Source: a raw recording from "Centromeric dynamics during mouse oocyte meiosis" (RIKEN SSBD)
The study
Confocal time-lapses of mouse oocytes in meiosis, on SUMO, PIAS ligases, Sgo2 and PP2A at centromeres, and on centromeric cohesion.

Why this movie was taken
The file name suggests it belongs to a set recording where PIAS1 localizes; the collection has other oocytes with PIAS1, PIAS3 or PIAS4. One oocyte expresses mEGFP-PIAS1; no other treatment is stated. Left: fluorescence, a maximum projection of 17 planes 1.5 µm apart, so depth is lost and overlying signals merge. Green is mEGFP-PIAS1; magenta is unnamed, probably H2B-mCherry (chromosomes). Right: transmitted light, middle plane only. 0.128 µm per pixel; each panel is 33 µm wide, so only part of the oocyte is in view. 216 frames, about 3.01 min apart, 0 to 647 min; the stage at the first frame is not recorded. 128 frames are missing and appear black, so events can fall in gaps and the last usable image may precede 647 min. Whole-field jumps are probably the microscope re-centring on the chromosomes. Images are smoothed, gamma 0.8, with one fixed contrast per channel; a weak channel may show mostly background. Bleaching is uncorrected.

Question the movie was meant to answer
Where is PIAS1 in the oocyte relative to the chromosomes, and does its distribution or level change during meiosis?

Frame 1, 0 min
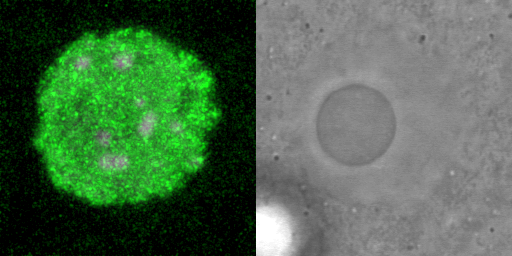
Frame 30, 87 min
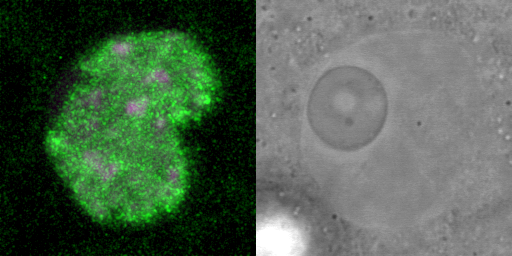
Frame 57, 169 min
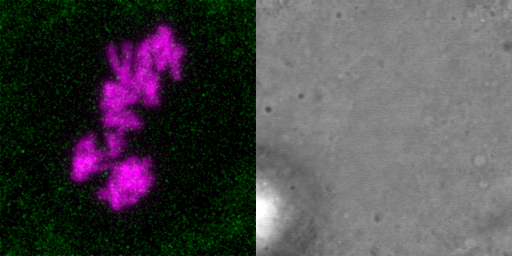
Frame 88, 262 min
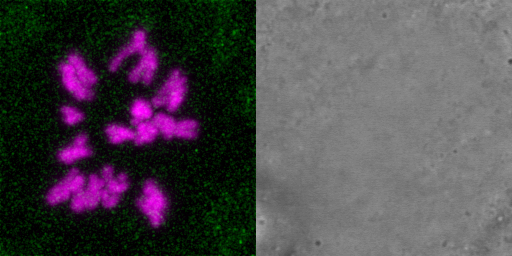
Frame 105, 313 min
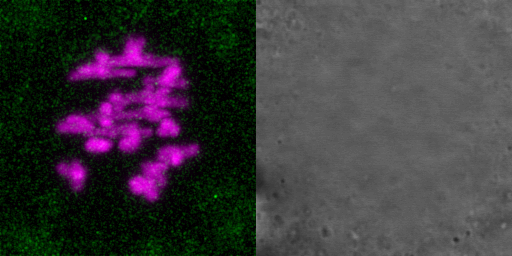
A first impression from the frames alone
PIAS1 becomes kidney-shaped while the transmitted-light nucleus still looks smooth and nearly round. Seen: at 87, 90 and 108 min PIAS1 has a deep indentation, and both PIAS1 and the histone signal are absent from it. In transmitted light the same area is still smooth and granule-free, and a faint curved border seems to pass outside the indentation. Geometry: a maximum projection can hide a notch but cannot create one, so any mid-plane nucleoplasm containing PIAS1 should fill the notch. Inference: chromatin with bound PIAS1 may be retracting from part of the envelope, leaving PIAS1-poor nucleoplasm. That differs from the earlier reading of envelope folding, and would mean much of the PIAS1 is already bound before breakdown. Alternatives: the clear zone is organelle-free cytoplasm next to a folded envelope, or the transmitted plane does not match the fluorescence planes.

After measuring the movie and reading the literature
Dent in PIAS1 nucleus: fold or retreat unresolved
Before its nucleus breaks down, one mouse egg shows a growing dent in its PIAS1-and-chromatin mass facing a smooth area in transmitted light, and the movie cannot tell whether the nuclear envelope is folded in or chromatin has drawn back inside a round nucleus.

The test that would decide this finding, an envelope label or the raw planes, is unavailable. The substitute, a search for the envelope's bright rim, found it on convex flanks but neither along the notch nor across its mouth. The cause of the dent is therefore untested, and the first reader's curved outer border is not confirmed.

What is seen, in one oocyte: in the hour before breakdown the PIAS1 mass becomes kidney-shaped. Solidity falls from 0.95-0.97 in 10 early frames to 0.91-0.94 in 7 of 7 usable frames from 78 to 108 min, and histone follows, less clearly in the last two. The edge of the granule-free zone, which matched PIAS1 within about a micrometre earlier, lies a median 2-4.5 µm beyond it on the notch side in 6 of 6 frames from 78 to 105 min, from few angles each. Notch texture resembles nucleoplasm in all six, but is smoother than the range of cytoplasm patches in only three.

A maximum projection can hide a gap but not make one, and brightness scaling cannot explain the same gap in both channels. Projection does, however, hide the true depth and envelope shape, and mixes lobes into the halo measurements. Missing frames hide the onset.

The reader proposes that bound PIAS1 retreats with chromatin from a round envelope. Siblings give an indirect test. In 3 of 3 other PIAS1 oocytes chromatin is lobed inside a rounder nucleus, with dim PIAS1 between lobes. Deep gaps hold 0.22-0.35 of body intensity in two of them, against 0.01-0.11 in this notch; the third, L4, overlaps at 0.08-0.21. Background subtraction may lower the value here by up to about 0.075. Histone is lower in four notch frames but near sibling values in four others, mostly with small zones. This leans slightly to a fold filled with organelle-poor cytoplasm (about 48%), over retraction (about 40%). The smooth texture and missing notch rim speak against a simple fold. What would press on the envelope is unknown; no cytoskeleton was imaged.

Finished breakdown is unlikely by 108 min: PIAS1 on chromatin and the nucleolus persist, whereas in L9 bound PIAS1 falls by more than half within about 12 min of halo loss. From 87 min the nucleolus protrudes up to 2.6 µm from the PIAS1 outline in 6 of 6 frames, so that outline need not mark the envelope. A dent pressing from the other side could also do this.

The nearest opened paper reports inward dents before breakdown in HeLa nuclei without chromatin-envelope separation; a review describes chromosomes detaching in late mouse germinal vesicles. Either reading is a case of known behaviour. The source article was not found.

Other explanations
1) Chromatin with bound PIAS1 retracting inside a rounder envelope (the reader's reading; about 40%). For: smooth notch, transmitted border 2-4.5 µm outside PIAS1 in 6 of 6 frames, no rim on the notch contour, lobed chromatin in rounder nuclei in 3 of 3 PIAS1 siblings, and the protruding nucleolus, which shows that the PIAS1 outline need not be the envelope. Against: no rim outside the notch either, and a weaker PIAS1 halo than in 2 of 3 siblings. It needs a smaller soluble pool in this oocyte, which cannot be measured since there was no early gap.
2) Early leakiness with soluble protein lost and bound protein kept (about 8%). For: a review describes permeability before visible breakdown. Against: cytoplasmic green does not rise (29.8 to 27.9, f27 to f37), and in L9 the body falls 444 to 173 within about 12 min of halo loss while here it stays 377-411 for 30 min.
3) Plane or focus mismatch (about 4%). Against: match in frames 1-20 and the flank rim on PIAS1. For: focus varies, and nucleolar contrast inverts at f37.
4) Display or projection artefact making the dent: rejected, see full report.

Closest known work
Nearest opened: PMC10338514 (passages). HeLa nuclei show inward deformations before envelope breakdown that track chromatin condensation. Same: a lasting inward dent before breakdown. Different: somatic cells with an Emerin envelope label; they saw no chromatin-envelope separation in 11 cells, which favours a fold.
PMC11503394 (passages opened): review of mouse oocytes; chromosomes detach from the envelope as it destabilises and permeability rises before visible breakdown. Same: chromatin leaving the envelope in late germinal vesicles. Different: no PIAS1, and no one-sided notch in the passages read.
PMC7028370 (abstract only): actin-driven envelope rupture in starfish oocytes.
What is left as new is only a description: one live oocyte where PIAS1 and histone share a one-sided dent facing a smooth transmitted area.

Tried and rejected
Notch green alone as a test of nucleoplasm versus cytoplasm: not decisive, since cleared cytoplasm round chromosomes after breakdown is also dim (24-26 against 34-48 far away, f47-f55). Distance-matched outside controls: the notch has about as much green as outside, or less, and slightly more red, explicable by blur at a concave edge. Automatic border finding fails near the nucleolus, so only the right side was used. The a check notch picker chose the nucleolar side at f37; not used. Rim search found neither notch nor hull rim. Brightened transmitted views of L2 and L4 were saturated and replaced by high-passed images. A fully background-matched, distance-matched histone comparison across oocytes was not run.

